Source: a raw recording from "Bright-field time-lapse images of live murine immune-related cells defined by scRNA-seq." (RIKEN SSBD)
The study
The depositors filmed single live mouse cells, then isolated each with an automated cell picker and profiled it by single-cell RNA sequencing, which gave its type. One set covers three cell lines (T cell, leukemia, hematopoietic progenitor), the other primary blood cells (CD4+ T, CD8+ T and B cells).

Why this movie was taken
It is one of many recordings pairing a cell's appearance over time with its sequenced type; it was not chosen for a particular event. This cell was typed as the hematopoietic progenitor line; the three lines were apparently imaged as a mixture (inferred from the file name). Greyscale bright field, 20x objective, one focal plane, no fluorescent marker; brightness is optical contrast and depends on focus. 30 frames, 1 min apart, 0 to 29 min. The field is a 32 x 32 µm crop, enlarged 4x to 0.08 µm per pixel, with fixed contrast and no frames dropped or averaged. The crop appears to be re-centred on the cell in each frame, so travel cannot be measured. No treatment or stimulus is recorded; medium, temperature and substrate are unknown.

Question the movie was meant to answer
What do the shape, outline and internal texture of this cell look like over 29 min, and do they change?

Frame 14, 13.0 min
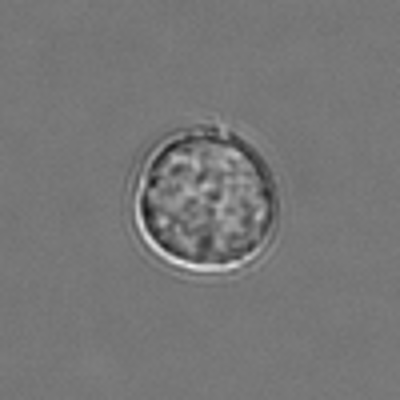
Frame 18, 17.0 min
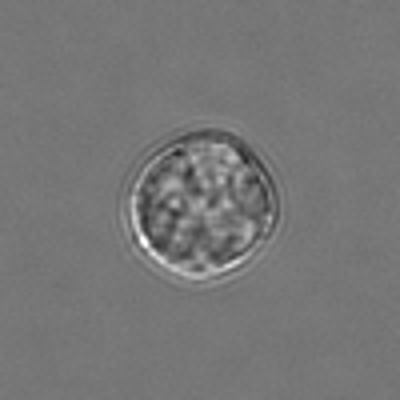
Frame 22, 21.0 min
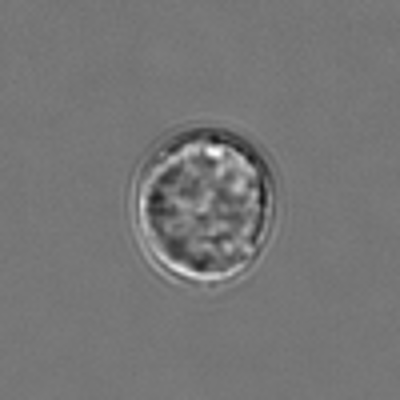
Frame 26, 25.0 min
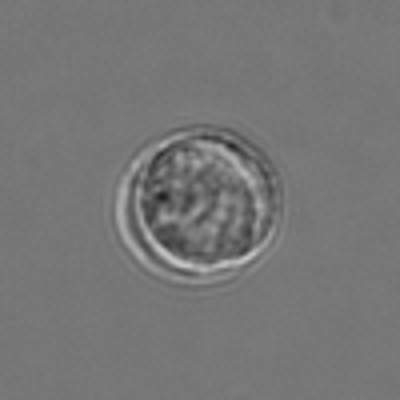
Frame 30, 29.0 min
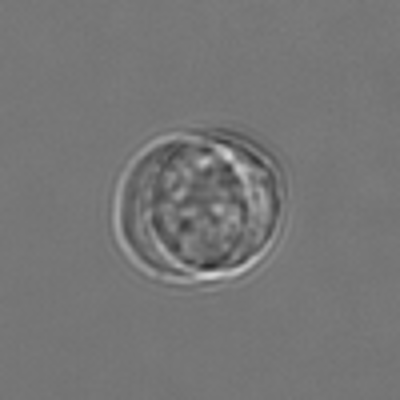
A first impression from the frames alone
A clear, closed disc nearly as wide as the cell persists and slides against the granular body. The frames show a smooth cap at 22 min. From 23 min, and most plainly at 26 min, its edge continues through the granular body as a closed curve about 10-11 µm across. Its offset falls by 24 min, rises to about 3 µm at 26 min and then narrows, with no clear change in its size. From other work, ordinary blebs retract within a minute or two and usually cover only a small part of the surface. A structure lasting at least 7 min at almost the cell's own diameter is therefore unusual. Inference: it is a giant bleb or membrane balloon, an early lytic swelling, a ghost, or a second transparent cell.

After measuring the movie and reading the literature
Clear disc is probably a double exposure
The clear disc that seems to slide over this one mouse blood progenitor cell is most likely a second picture of the same cell, because the empty background grows quieter as the disc appears, as it does when two images are averaged.

What is seen, in one cell, is real: a second outline overlaps the granular body in all eight frames from 23 to 30, first as a faint cap and later as a closed ring. What caused it is inferred. The raw exposures and the uncropped field, which would settle it, are not available.

The outline's size is a first clue. In the four frames where both discs could be fitted cleanly, each is about 11 um across, like the single round cell at frame 14. A bleb need not match the cell's diameter; a second picture of the cell would.

The strongest evidence lies outside the cell. Fine background noise is steady for 18 frames, then falls as the disc appears, reaching 0.706 of its starting value at frame 30; an equal average of two exposures gives 0.707. The loss is similar at all scales, as in control blends and unlike blur or small shifts, and the noise estimate recovered the right weight in six of six known blends. Membrane at the cell cannot quieten distant background. At frame 23 the loss is greatest at the bottom, where the cap lies, so the cap may carry more weight than the whole-frame figure suggests.

Several measurements speak against a simple reading. Texture in the overlap should equal the sum of the two crescents, but is lower in three of three frames, although crescent and overlap values roughly match half-weight single frames. The ghost rim at frames 23-24 is brighter than whole-frame weights predict, rim measurements are erratic, and autocorrelation was uninformative. The record says no frames were averaged in preparing this copy, so blending would lie upstream.

Elsewhere the full disc appears in none of five movies. Noise dips in two of five; an offset second rim is seen in one of those two, in three of 20 dip frames. Two movies have steady noise and single rims; one could not be assessed. A dip alone therefore does not make a double; the cell must presumably also move, which is untested. Interpolation between focal planes is a plausible but untested mechanism. Successive movie frames share no noise, so they are unlikely to be the images blended.

The nearest opened paper describes motion artefacts in projected two-photon movies; stable-bleb progenitors look different. No source paper was found. Nothing biological remains as new. The use is narrow: frames 23-30 of this movie should not be read as cell shape, and background noise is worth checking in others.

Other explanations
- Blend is real and a bleb coincides with it (about 3%). For: smooth, over-bright cap at f23. Against: full rim of cell size; local weight is higher at the bottom.
- Giant bleb, membrane balloon or lytic swelling without blending (about 2%). For: clear cap, low texture in the left crescent, failed additivity. Against: cannot quieten background well away from the cell.
- Second transparent cell or ghost without blending (about 2%). For: closed cell-sized outline. Against: same noise argument; none seen approaching in the crop at f20-22. The uncropped field, the direct test, is unavailable.
- Defocus, blur or subpixel re-centring alone (<1%): contradicted by the flat noise-power ratio.
- Blending of successive movie frames specifically (about 1% as the mechanism, inside the 93%): no shared noise in 22 of 22 consecutive pairs (0.04-0.05; controls 0.37 and 0.87).

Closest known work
- PMC3543396 (opened in passages), nearest for the artefact: in intravital two-photon movies average projection lowers noise, and projection without filtering increases motion artefacts. Same: combining exposures of moving samples. Differs: tissue, two-photon, adjacent frames; no doubled single cell.
- PMC4328143 (opened in passages), nearest for the bleb reading: zebrafish progenitors with a persistent large spherical front. Differs: pear-shaped polarised cells, not a second closed cell-sized outline.
- PMC11520405 (not opened; abstract): out-of-focus frames in label-free immune-cell movies; no doubled cells in the abstract.
Left as new: nothing biological; only a data-quality note for this one movie, with a weaker case in plate2_33.

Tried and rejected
- Texture autocorrelation: finds a shifted copy of the same frame (0.45-0.52) but not a blend of two different frames (0.12-0.18), so f24 and f30 peaks (0.19, 0.28) decide nothing.
- Rim amplitude along rays: scattered, cannot confirm weights.
- Additivity of texture variance (overlap = left + right): failed 3 of 3 with masks 10 px from rims; with 14 px some masks hold only 26-85 pixels.
- Central texture SD falls only to 0.80 of f8-22, less than the whole-cell fall from about 31-33 to 18-22; neither isolates blending from focus.
- Ellipse fits at f25, f26, f29 not used.
- Segmented area rise (about 127 to 135-155 um2) is the union of two outlines.
- Three scripts failed on a missing module.

